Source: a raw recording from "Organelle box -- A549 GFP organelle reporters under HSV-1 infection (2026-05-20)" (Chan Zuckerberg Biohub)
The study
Live A549 human lung adenocarcinoma cells, each well carrying one GFP-tagged organelle marker, were left uninfected or infected with mCherry-tagged herpes simplex virus 1 (MOI 3) and imaged by spinning-disk confocal every 3 h. The collection allows organelles to be compared with and without infection.

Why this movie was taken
It is one of 9 uninfected control fields (well D3) for COG8, a Golgi marker; 16 infected fields come from well C3. Fields of one well may overlap and are not independent replicates. Top left: COG8-GFP, a maximum projection that may not span the cells' whole depth. Top right: label-free phase reconstructed from brightfield, one plane. Bottom left: virus mCherry channel, one plane; no virus was added here. Bottom right: Hoechst (DNA), one plane. Eight frames, at 0 to 21 h after virus was added to the infected wells; 0.349 µm per pixel. Fluorescence is reduced in size, with fixed contrast and gamma 0.7; the brightest parts can saturate. Bleaching, drift and focus are uncorrected. Cells can move, divide or detach unseen between frames. The field was not chosen for what it shows and may be uneventful.

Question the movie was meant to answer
Without virus, what do the COG8-GFP signal, the nuclei and the cell layer look like over 21 h, and does anything change?

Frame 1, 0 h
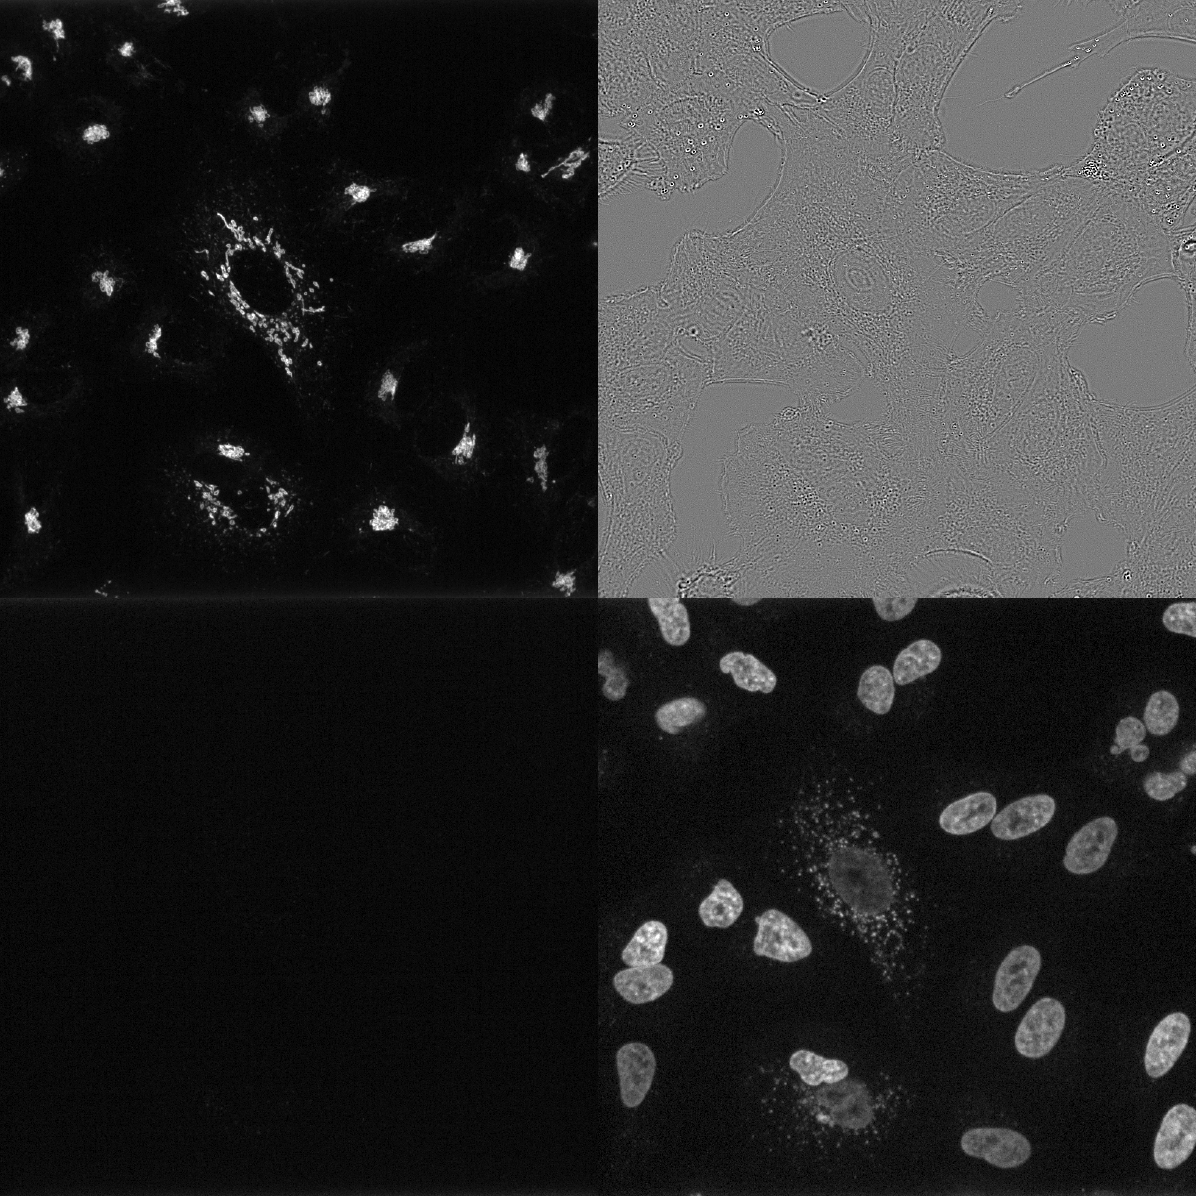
These A549 lung carcinoma cells form a flat, incomplete epithelial sheet, with phase showing thin spread cells and bare gaps over roughly a tenth of the field. COG8 is a subunit of the COG complex, a tether that catches vesicles recycling within the Golgi and so keeps glycosylation enzymes in their proper cisternae. COG8-GFP therefore marks where that traffic is concentrated. In most mammalian cells, microtubules and dynein gather Golgi stacks into a ribbon near the centrosome. This uninfected field sets the baseline against which HSV-1 effects on the Golgi can be judged.

Most cells have that arrangement now: one compact COG8 cluster beside each nucleus. Two cells differ strongly, one large and central, the other lower in the field. Their COG8 elements are scattered around the nucleus as short tubules and fragments, so Golgi dispersal occurs here without virus. The same two cells have dim nuclei and many cytoplasmic Hoechst puncta, possibly dye trapped in lysosomes or bound to mitochondrial DNA; stress, senescence or altered dye handling could be involved, but one frame cannot decide. At the right edge the Golgi is drawn out into long tubules instead, so interphase shape varies. A rounded, blebbing cell cut by the bottom edge has only sparse COG8 puncta and is probably in mitosis.

Elsewhere interphase nuclei are mostly smooth ovals, though some are lobed, and one near the right edge has small satellite bodies resembling micronuclei, suggesting earlier missegregation or nuclear damage. The mCherry channel is essentially empty, as expected without virus.

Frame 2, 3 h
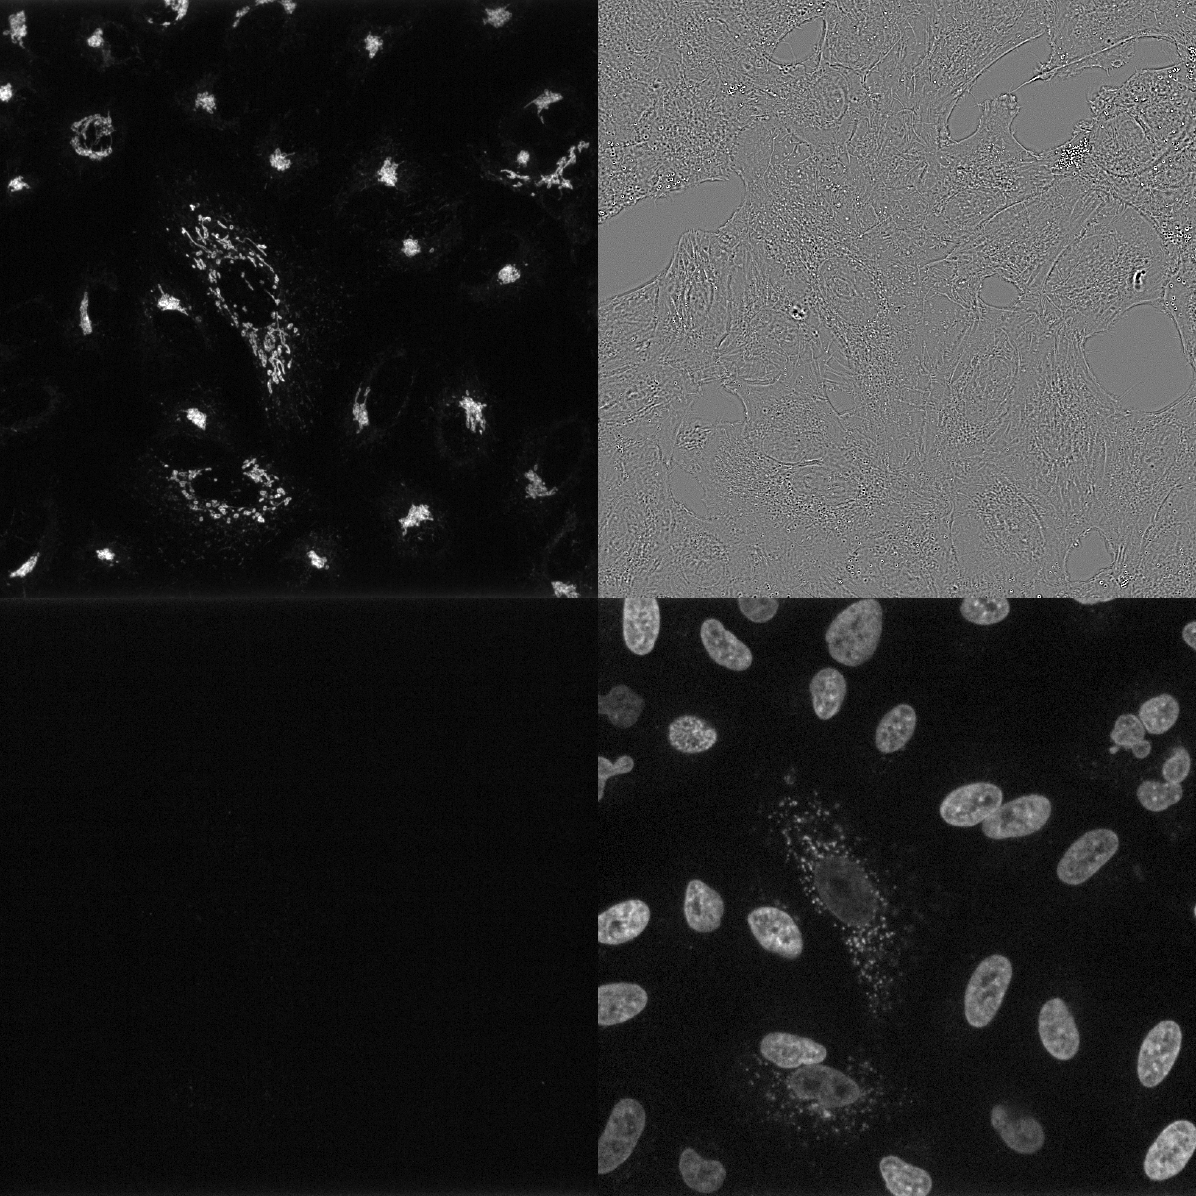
One cell near the upper left is probably entering mitosis. Its Hoechst-stained chromatin has become finely granular, as in prophase condensation, and its COG8 signal, a compact cluster in what is probably the same cell at 0 h, now forms an open ring of short elements around or over the nucleus. In other mammalian cells, kinases phosphorylate GRASP55 and GRASP65 in G2 and early mitosis, which blocks their tethering and unlinks the Golgi ribbon (PMC9263219) so that it can be partitioned; that fits this timing. A later frame must show whether it divides.

Where the rounded cell lay at the bottom edge, an indented interphase nucleus now sits beside compact COG8, so that cell has probably left mitosis and rebuilt its Golgi, although the edge hides its sister.

The two cells with scattered COG8 keep that arrangement, along with dim nuclei and cytoplasmic Hoechst puncta. Three hours without condensed chromatin argues against brief mitotic dispersal and favours a stable altered state.

Elsewhere, Golgi clusters remain compact while cells migrate and spread, cutting the bare area from about 11% of the field to about 3%. Several indented nuclei now look smoother, possibly because spreading flattens them. The virus channel remains empty.

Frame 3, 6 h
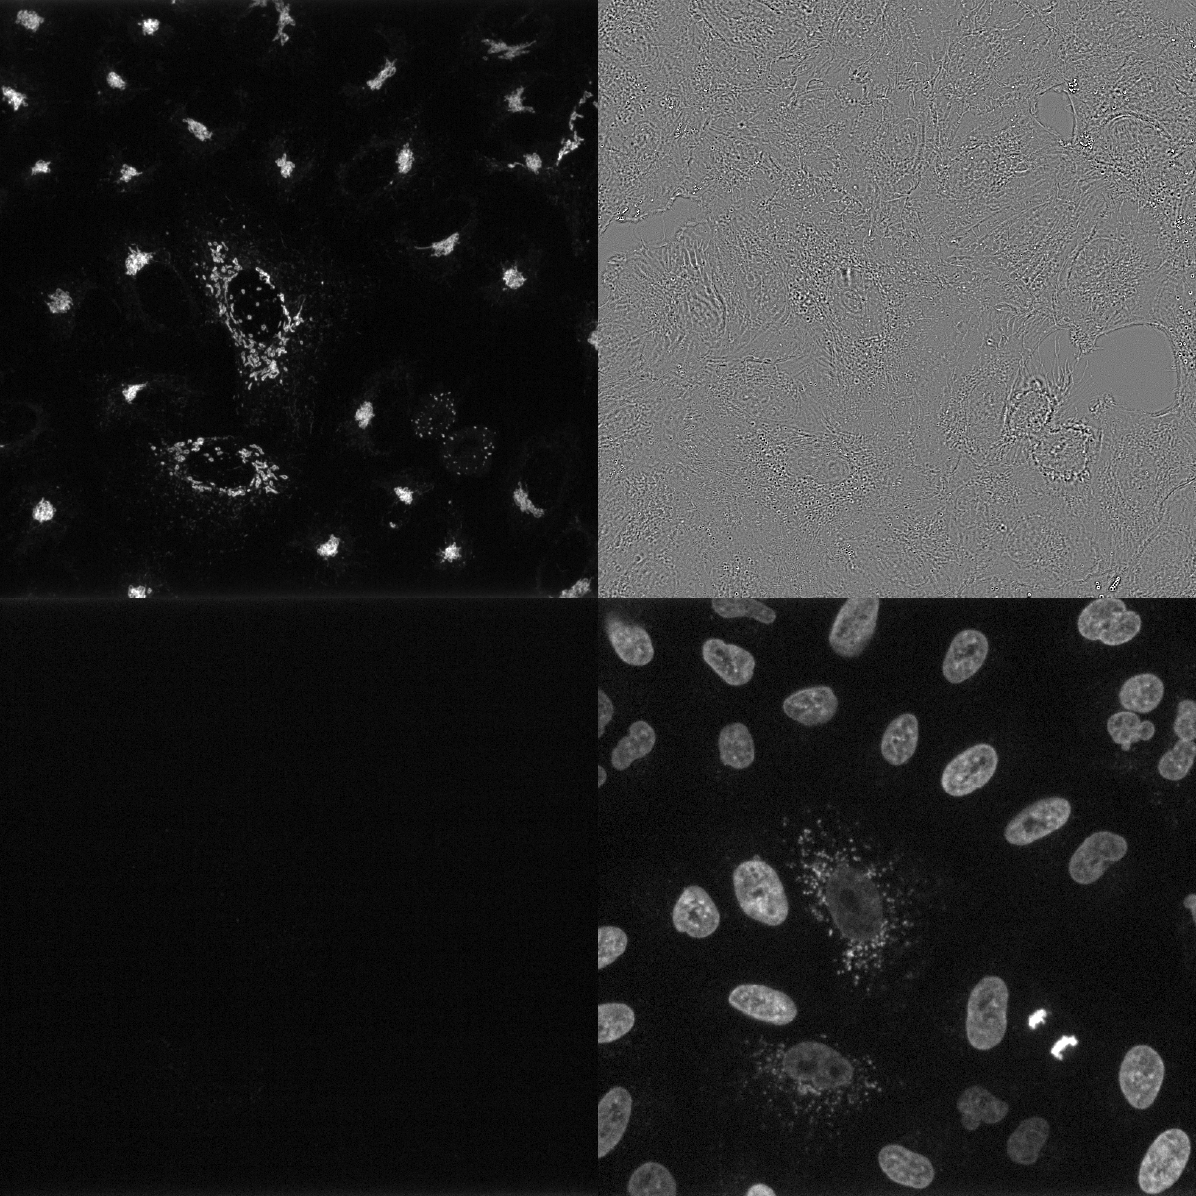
A cell beside the right-hand gap is finishing mitosis, in late anaphase or telophase: its chromatin has separated into two compact, intensely Hoechst-stained masses within joined, scalloped daughter cells, where phase suggests cortical blebbing. Its likely precursor was in interphase at 3 h with a clustered Golgi, so COG8 moved from that cluster to faint, dispersed puncta within one interval. In other mammalian cells, CDK1 and PLK1 drive such disassembly, letting both daughters inherit Golgi material.

The prophase-like cell at upper left has probably divided too: two small, dim nuclei now flank its former position, each with compact COG8, suggesting rapid Golgi reassembly. A similar pair lower in the field may be another unseen division. Neither lineage is certain.

The two altered cells stay undivided with scattered COG8, strengthening the stable-state reading; the central cell's elements have drawn closer around its nucleus. Spreading and migration have closed or narrowed most gaps, and the virus channel stays empty.

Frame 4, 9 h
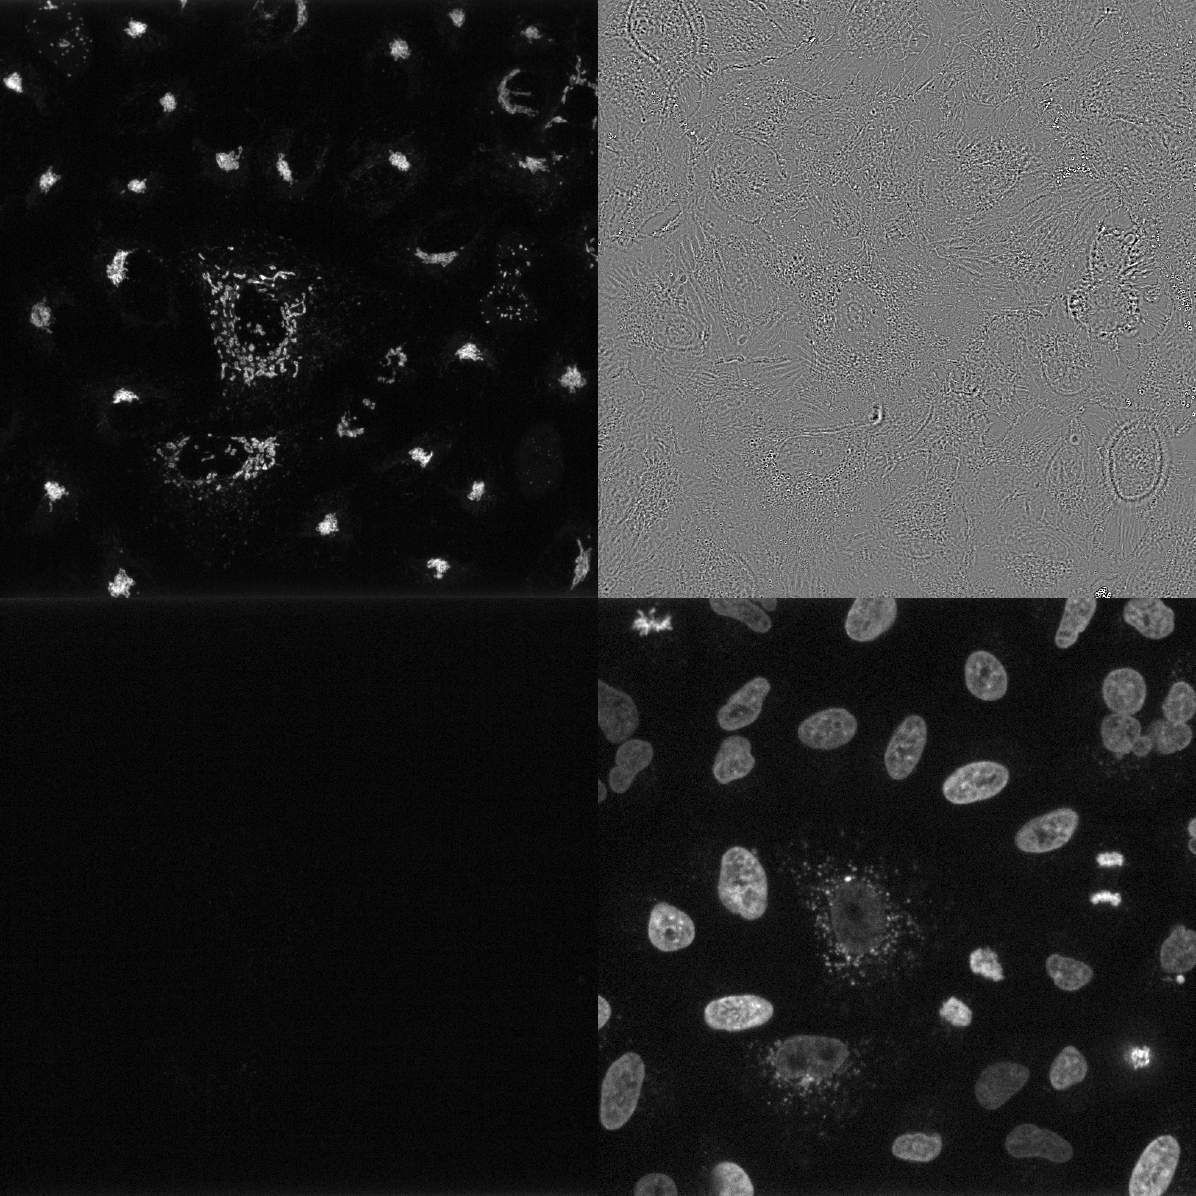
Several cells are dividing at once, so this frame catches the Golgi cycle at different stages. The upper-left cell has ragged condensed chromosomes, probably prometaphase, with COG8 in dispersed puncta. The rounded cell at lower right has compact chromatin and only COG8 haze. Farther up, on the right, a blebbing cell is in anaphase or telophase, with COG8 still punctate. All three have likely interphase precursors at 6 h with clustered COG8.

Near the center, two small, angular nuclei are probably newly formed daughters of the large nucleus seen there at 6 h. Each has COG8 in a loose patch of fragments, an intermediate suggesting that elements gather before becoming compact. The 6 h telophase cell has probably produced the two small nuclei to its right, each with compact COG8, supporting reassembly within about 3 h.

The two altered cells remain undivided. The central cell's COG8 still forms an open frame, so its earlier tightening was not progressive. Spreading and migration have largely closed the right-hand gap, and the virus channel remains empty.

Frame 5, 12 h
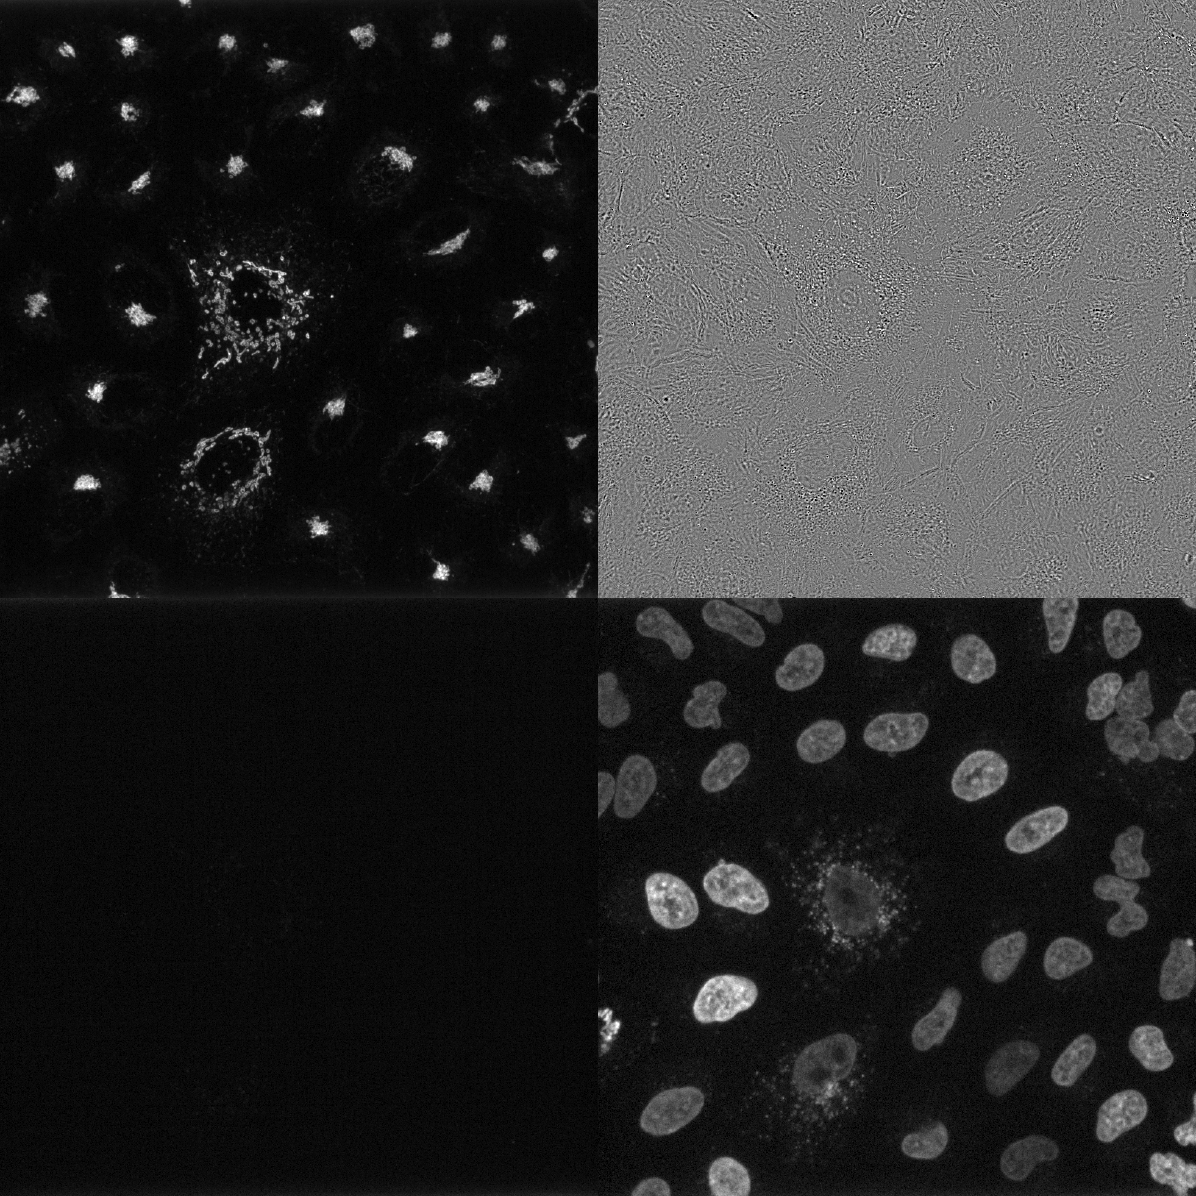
The cells that were dividing at 9 h have returned to interphase and rebuilt their Golgi. The anaphase/telophase cell on the right has given way to two re-spread daughters with decondensed nuclei, one irregular and the other dumbbell-shaped, each with a compact COG8 cluster. The rounded lower-right cell has probably divided too. Near the center, the newborn pair's loose COG8 patches are now single clusters beside larger, smoother nuclei, supporting gathering before compaction, probably by dynein along microtubules.

At upper right, two nuclei with compact COG8 replace one nucleus that had an open COG8 ring. As at 3–6 h, this may be ring-like unlinking before an unseen division, although neighboring nuclei are crowded. A left-edge cell now has condensed chromosomes and punctate COG8, so division continues.

The two altered cells remain undivided. The lower one's COG8 has rearranged into a nearly complete perinuclear ring, so its dispersed Golgi is persistent but mobile. The virus channel stays empty.

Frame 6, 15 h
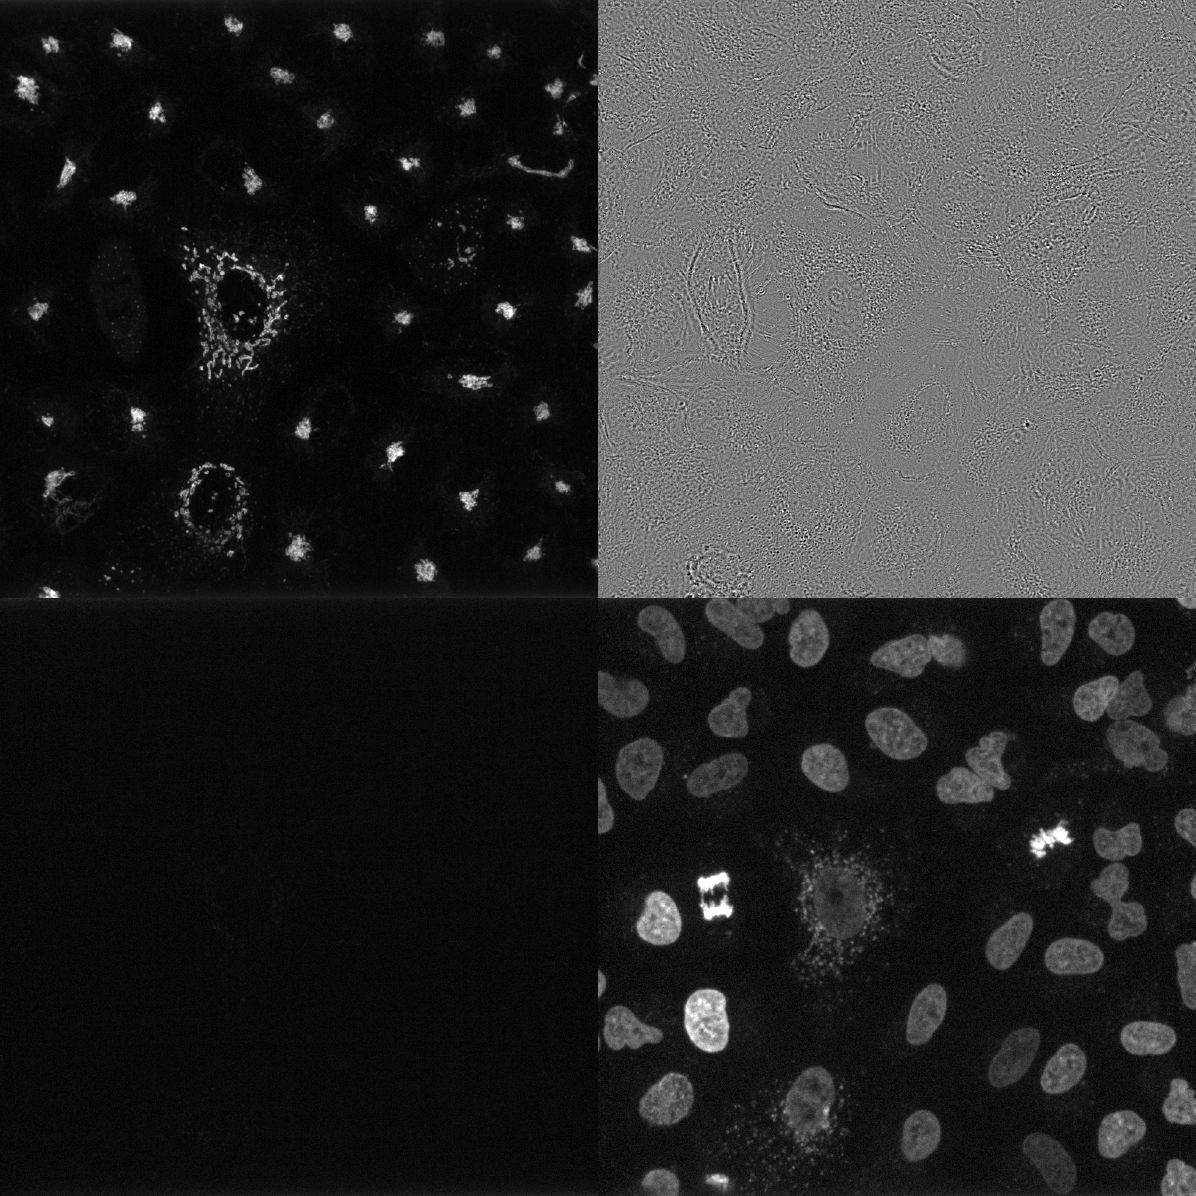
Division continues, and three mitotic cells show COG8 at different degrees of dispersal. The ragged prometaphase or metaphase cell at right keeps a few Golgi remnants among puncta, the condensed lower-left cell has sparse puncta, and the anaphase cell left of center has mostly diffuse COG8 haze. The later-looking anaphase cells at 6 and 9 h still had clear puncta, so dispersal does not simply deepen as mitosis advances: cells may differ, or puncta may re-form late in anaphase. Here the chromatin sets are only about 10 µm apart and joined by strands, either trailing arms or bridges; persistent bridges could help generate the lobed nuclei seen here.

At upper right of center, a cell whose 12 h Golgi was a cluster trailing a faint COG8 network over the nucleus has probably divided into two adjoining, irregular nuclei, each near compact COG8, again linking Golgi opening to division. A lower-left interphase cell now shows a similar cluster and network, so it may be next.

Opening is not always mitotic, however. Near the right edge, the undivided cell with satellite nuclear bodies has stretched its Golgi from about 15 to 23 µm along its nucleus.

The left-edge mitotic cell has probably exited, leaving an irregular interphase nucleus with clustered COG8. The two altered cells remain undivided; COG8 has tightened slightly around the lower nucleus but not the central one. The virus channel stays empty.

